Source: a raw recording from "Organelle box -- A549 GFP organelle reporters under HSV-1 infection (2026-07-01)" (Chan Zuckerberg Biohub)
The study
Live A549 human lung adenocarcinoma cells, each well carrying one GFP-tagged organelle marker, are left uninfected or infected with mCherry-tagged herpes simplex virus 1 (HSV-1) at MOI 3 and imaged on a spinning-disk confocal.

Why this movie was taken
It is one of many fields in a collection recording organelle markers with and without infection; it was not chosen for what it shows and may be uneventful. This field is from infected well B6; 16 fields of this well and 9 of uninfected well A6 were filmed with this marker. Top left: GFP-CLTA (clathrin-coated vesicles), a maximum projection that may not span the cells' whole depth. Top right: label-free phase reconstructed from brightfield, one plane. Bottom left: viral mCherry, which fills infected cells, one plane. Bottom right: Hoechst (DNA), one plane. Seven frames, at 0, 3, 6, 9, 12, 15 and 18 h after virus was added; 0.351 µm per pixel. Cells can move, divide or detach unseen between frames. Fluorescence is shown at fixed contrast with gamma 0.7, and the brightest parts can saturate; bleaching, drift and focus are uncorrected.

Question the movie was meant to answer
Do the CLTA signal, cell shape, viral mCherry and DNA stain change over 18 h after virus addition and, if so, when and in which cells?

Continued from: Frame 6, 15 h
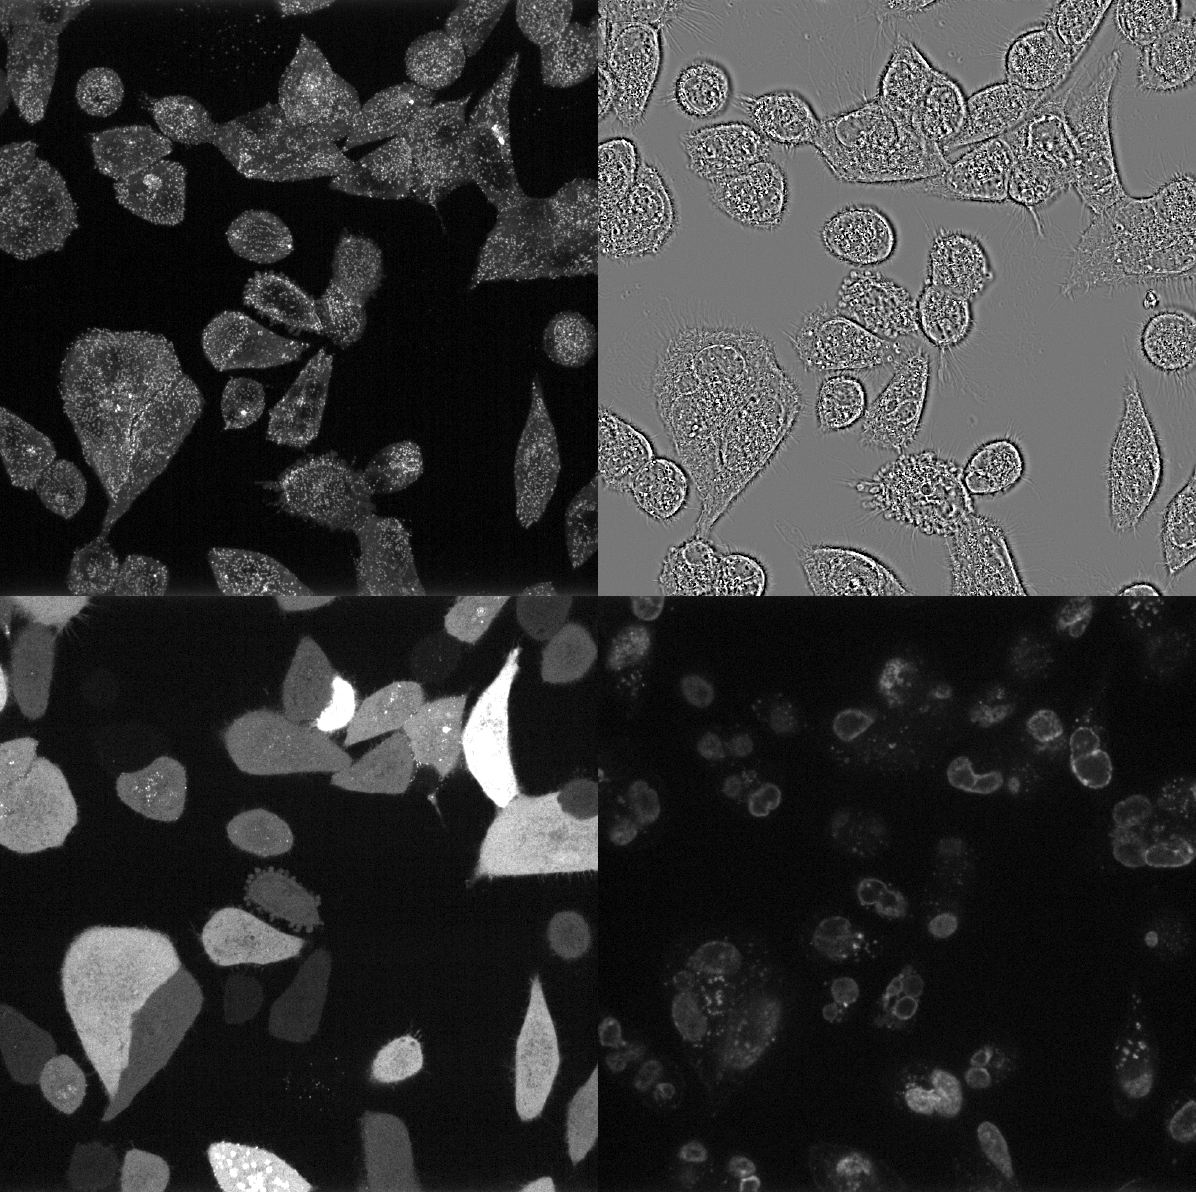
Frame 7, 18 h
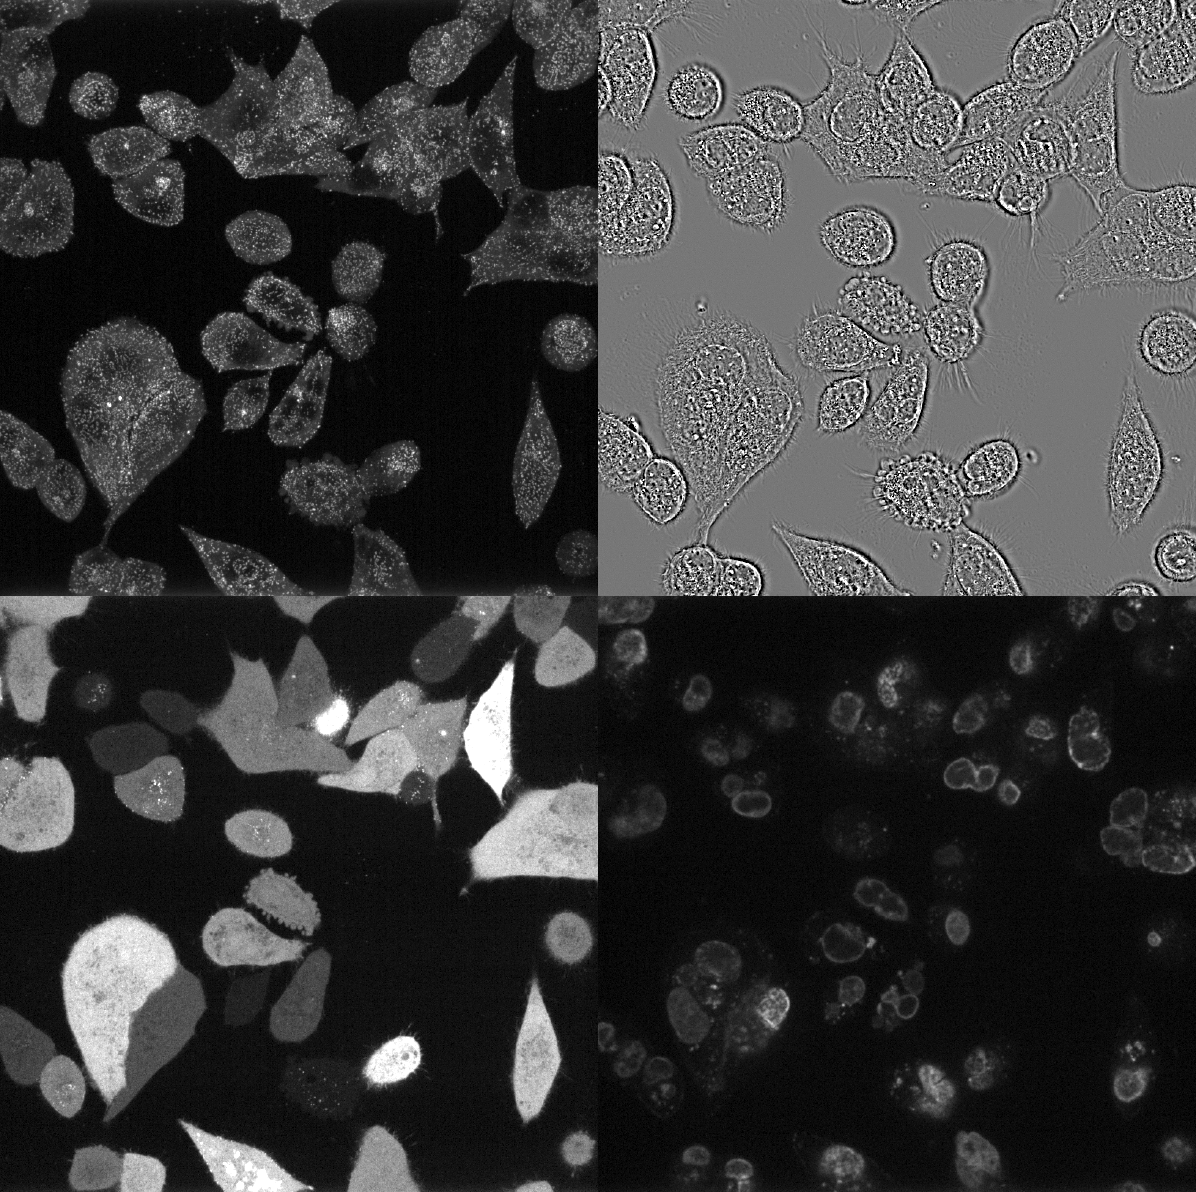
Viral expression is now reaching the last holdouts, while the first starters level off. The three cells positive at 6 h hold nearly constant, at different levels, from 15 h; many later starters still climb, including the large spread cell, the lower cell of the upper sheet and the small cell beside the blebbing one, which begins to saturate. Production may be slowing to match loss, as host and viral synthesis change late in infection. Three upper-left cells near background at 15 h fill faintly with mCherry, and the lower-central blebbing cell, spotted earlier, now gains a faint diffuse fill; these could be slow first-round infections or, now more plausibly, targets of new virions. The large spread cell's partner hardly changes, so expression still differs sharply between neighbours. The two rounded central-column cells stay at background.

Infection has not stopped shape control: the wide upper-sheet cell sends out new protrusions, even as its saturated small neighbour shrinks in this plane, perhaps rounding or lifting.

CLTA puncta persist throughout. The tall cell's compact perinuclear cluster has loosened into a few bright spots, while a reporter-negative central-column cell gains one; neither tracks infection. More nuclei show rims, and the partner's shows a netted, patchy pattern, consistent with chromatin displacement, though focus may contribute.

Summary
In these A549 cells, clathrin light chain cycles between cytosol and coats that bud vesicles from the plasma membrane, Golgi and endosomes, while HSV-1, in other work, uses the nucleus for gene expression and DNA replication and Golgi and endosomal membranes for envelopment. At 0–3 h the cells keep flat sheets, CLTA puncta and many perinuclear clusters, with viral mCherry at background. By 6 h three cells show faint mCherry, while many more have already pulled in, left retraction fibres or blebbed. At 9 h four cells are strongly positive and at least a dozen dim, and Hoechst rims appear around darker nuclear interiors. Expression reaches most cells by 12 h and climbs steeply by 15 h; at 18 h it is starting in some holdouts while the first three positives have levelled off. Cell cover falls from about 78% of the field at 3 h to 42% at 12 h. Cells still reshape: one early positive respreads at 15 h, and another cell sends out protrusions at 18 h. CLTA puncta persist throughout, but most early clusters disperse.

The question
Yes, all four signals change, with limits on cause. Viral mCherry rises from three cells at 6 h to most by 12–18 h, at very different rates; uninfected fields stay at background. Cell shape changes mainly between 3 and 9 h, but contraction begins in cells without detectable mCherry and does not follow its level. Three uninfected fields instead spread to cover 88–98% by 18 h, while two other infected fields contract as this one does. CLTA loses many compact perinuclear clusters by 6–9 h, in positive and negative cells alike, while puncta remain; uninfected cells keep their clusters, and Golgi fragmentation is known in HSV-1 infection [PMC7948757]. Hoechst dims in both wells, but more here, and nuclei with clearly brighter edges rise from about 5% at 0–6 h to over a third at 18 h, against 3–10% in uninfected fields. This fits chromatin displacement [PMC6832731], though focus contributes. These changes therefore belong to the infected well rather than to imaging, but only one well of each kind was compared.

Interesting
1. Cells separate and bleb before, or with little, mCherry. The lower-central cell blebs from 9 h but is only faintly filled at 18 h; two central-column cells round up at background. In other work rounding and blebbing mark later stages of infection [PMC7948757]. Because uninfected cells spread under the same imaging, light stress is an unlikely cause; infection below reporter detection, stalled infection or a response to the inoculum remain. The observation is firm, the cause open. Stain for ICP4 and compare a mock inoculum and inactivated virus.

2. Reporter onset does not predict accumulation rate or final level. The tall upper-right cell is faint at 9 h, yet overtakes its earlier-positive neighbour by 12 h and saturates, while that neighbour levels off; the large spread cell outpaces its touching partner. Genome number or host state may set the rate. I am confident of the difference, though not its cause. Count incoming genomes and image every few minutes.

3. Bright mCherry spots occur in only some cells, including the strong bottom cell from 9 h. In the lower-central blebbing cell they appear at 12 h and multiply at 15 h, before a diffuse fill is clear at 18 h. They could be engulfed material, lysosomal protein or viral assemblies; spots that precede the fill could mean uptake from neighbours. Their identity is unknown; stain LAMP1 and capsid, or use correlative electron microscopy.

